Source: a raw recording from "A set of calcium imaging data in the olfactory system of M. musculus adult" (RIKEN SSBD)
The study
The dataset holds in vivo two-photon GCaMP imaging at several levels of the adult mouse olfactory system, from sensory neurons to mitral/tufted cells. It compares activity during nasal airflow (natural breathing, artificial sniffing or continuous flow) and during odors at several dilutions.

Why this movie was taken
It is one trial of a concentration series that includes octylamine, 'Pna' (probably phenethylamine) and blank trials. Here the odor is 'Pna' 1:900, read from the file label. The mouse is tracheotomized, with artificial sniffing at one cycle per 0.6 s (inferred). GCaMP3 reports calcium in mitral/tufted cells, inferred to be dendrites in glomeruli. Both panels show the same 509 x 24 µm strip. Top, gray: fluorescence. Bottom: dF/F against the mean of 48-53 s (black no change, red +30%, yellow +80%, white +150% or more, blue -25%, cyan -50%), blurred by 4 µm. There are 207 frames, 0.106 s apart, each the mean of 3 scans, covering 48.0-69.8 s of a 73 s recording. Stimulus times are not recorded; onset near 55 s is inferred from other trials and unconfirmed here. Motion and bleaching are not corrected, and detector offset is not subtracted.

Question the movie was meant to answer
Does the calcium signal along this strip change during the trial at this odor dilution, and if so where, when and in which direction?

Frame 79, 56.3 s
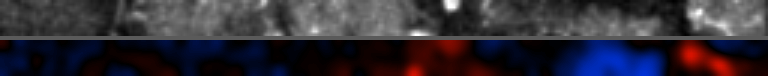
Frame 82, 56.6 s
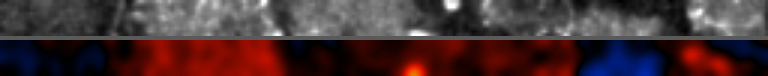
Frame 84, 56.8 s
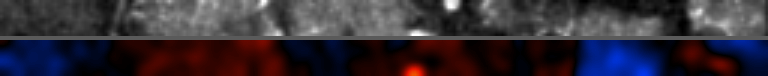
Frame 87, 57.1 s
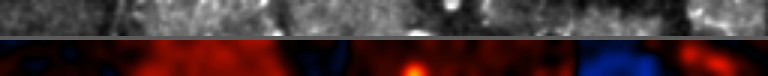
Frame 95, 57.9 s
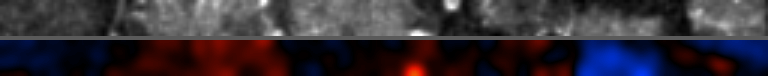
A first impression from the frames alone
Odor may hold back a response that clean air or valve switching evokes by itself. Seen: at 55.4 s, when the earlier rhythm predicts a crest, this glomerulus is below its mean. It is only weakly raised at 56.0 s, then pulses to 15-20% from 56.5 s. From the notes: in the blank it rises earlier (about 56.2 s) and higher (nearly 40%), and has no offset burst. Inference: the excitation may be a flow or solvent response that 'Pna' delays and reduces, and the offset burst may be this drive unmasked. The blank response, the smaller odor response and the burst would then share one mechanism, so a small positive dF/F here could conceal odor inhibition.

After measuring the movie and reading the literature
Odors may mask a response in the blank
One smell-processing unit in one mouse brightened more in the single no-odor trial than in all four odor trials we could compare, which suggests odors may hold back a drive present without them; a flare at odor end in two of the four does not behave as a simple release of what was held back.

Two tests limit this finding before anything else: blank variability cannot be measured, because there is one blank, and the idea that the offset burst is the withheld drive set free came out against. The burst shrinks as the withheld response grows (withheld 3.5, 5.2, 17.0, 22.6; bursts 60, 53, 12, -2%).

The pixels do show what the first reader described. The glomerulus about 100-182 um along the strip is below its mean at 55.4 s, unraised at the 55.95 s crest, pulses at 14-18% and bursts to 60% at 61.3 s; in the blank it reaches 41% at 56.3 s, ends near 62.4 s and does not burst. Averaged over three sniffs, the early blank response (22.6%) exceeds all four odor trials (2.4-8.2%). This is one glomerulus in one mouse.

The part of the interpretation that survives is that odors may reduce a rise they do not cause. The rise begins between 55.94 and 56.78 s in five of five trials, after odor effects in neighboring glomeruli (mostly 55.09-55.30 s). It ends at 62.18-62.39 s in the blank and both Pna trials, more than a second after odor effects end. Octylamine pushes the glomerulus below baseline in both trials, more at the stronger dose. That a common drive underlies these rises is inference.

Much speaks against the fuller story. Pna shows no dose effect across a ninefold dilution. Octylamine does not delay the rise; Pna does, by about a sniff or less, with sniff phase uncontrolled. The blank dips before rising too, so the early dip is not odor-specific. The burst exceeds the blank's own peak and occurs for one odor of two. The blank has a dimmer baseline and a displaced strip; in absolute units its excess over Pna900 is 2.2-fold early but slight from 57.4 s. Over the whole window including the burst, blank and Pna900 are close (15.7 v 12.3%). A neighboring glomerulus rebounds in four of four odor trials, so ordinary rebound is available as an explanation.

Averaging, blur and motion cannot create a response of this size and duration, but a single-plane strip cannot exclude a focus or state change between the blank and the rest.

Glomerular responses to airflow (PMC13116878) and odor antagonism (PMC7335155) are known; what is left is this particular combination. The source paper could not be opened (a check gives no text). I put the reduced claim at about 45%, burst-as-unmasking at about 20%. Interleaved blanks, solvent-only trials and valve records would decide.

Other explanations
1. Trial-order or trial-to-trial difference (about 25%). For: one blank, which is file 1, dimmer and displaced; the late absolute difference from Pna900 is small; the blank also dips before its rise. A bright spot at x 440-458 also rises through the blank window, and in octylamine 1:300 (mean 8.4 and 8.2%), so other structures vary by trial. Against: octylamine files 2 and 3, at nearly the same strip position as the blank, already lack the overshoot and fall below baseline.
2. Pna weakly excites this glomerulus, and the burst is post-inhibitory rebound or an OFF response unrelated to the blank (about 25%). For: similar Pna responses at both doses, later rise in Pna only, burst only in Pna, burst above the blank's peak, inverse relation of burst to withheld response; the glomerulus at x 580-655 is suppressed and rebounds in 4 of 4 odor trials, above threshold until 63.9-68.7 s. Against: common end near 62.2-62.4 s with the blank.
3. Valve or flow transient at offset (under 5%): no burst in the blank, although its valve state is unknown.
4. Motion, focus or display (under 5%): next glomerulus (x 295-400) stays flat in the blank (mean -0.2%) and has no Pna burst.

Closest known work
Nearest opened: PMC13116878 (passages): airflow responses in about 50% of glomeruli in sensory axons and about 80% in mitral dendrites, citing Iwata 2017. Same: glomeruli driven without odor. Differs: no comparison of blank with odor trial.
PMC7335155 (passages): widespread antagonism between odors in sensory neurons. Differs: defined mixtures, no offset burst.
PMC8691435 (passages): honey bee glomeruli respond to clean air and odor superposes, reversing air-evoked inhibition in two glomeruli and adding inhibition in two.
PMC11908152 (passages): mitral/tufted glomeruli whose response drops as concentration rises. PMC6397952 (passages): cells selective for concentration decrements, an alternative for the burst. PMC6597857 (passages): rare clean-air responses, and post-odor transients attributed to incomplete clearance.
Left as new: only this case, a larger response in one blank than in four odor trials in one glomerulus, with an offset burst for one odor of two.

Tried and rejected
Burst proportional to withheld response: tested, inverse. Delay as an independent measure: under about one sniff with differing phase, and absent for octylamine. Dip at 55.4 s as odor-specific: the blank dips too, later. The left-edge glomerulus as independent support: its far part (x 5-60) shows the same blank rise (56.25 s) and Pna bursts (61.23, 61.54 s), but scattered light from its neighbor is not excluded. Motion, repeated frames, saturation: rejected. Second blank: unavailable. One failed script was rerun as a check.
Processing: three-scan averaging (0.106 s) leaves about 5.6 frames per sniff, so it cannot create a response lasting seconds but blurs onset by about a frame. The 4 um blur is far smaller than the glomerulus. The excerpt starts at 48 s, so slower drift before it is unseen. The percent baseline inflates the blank, hence the absolute check. A single plane and strip cannot exclude a focus change between trials.

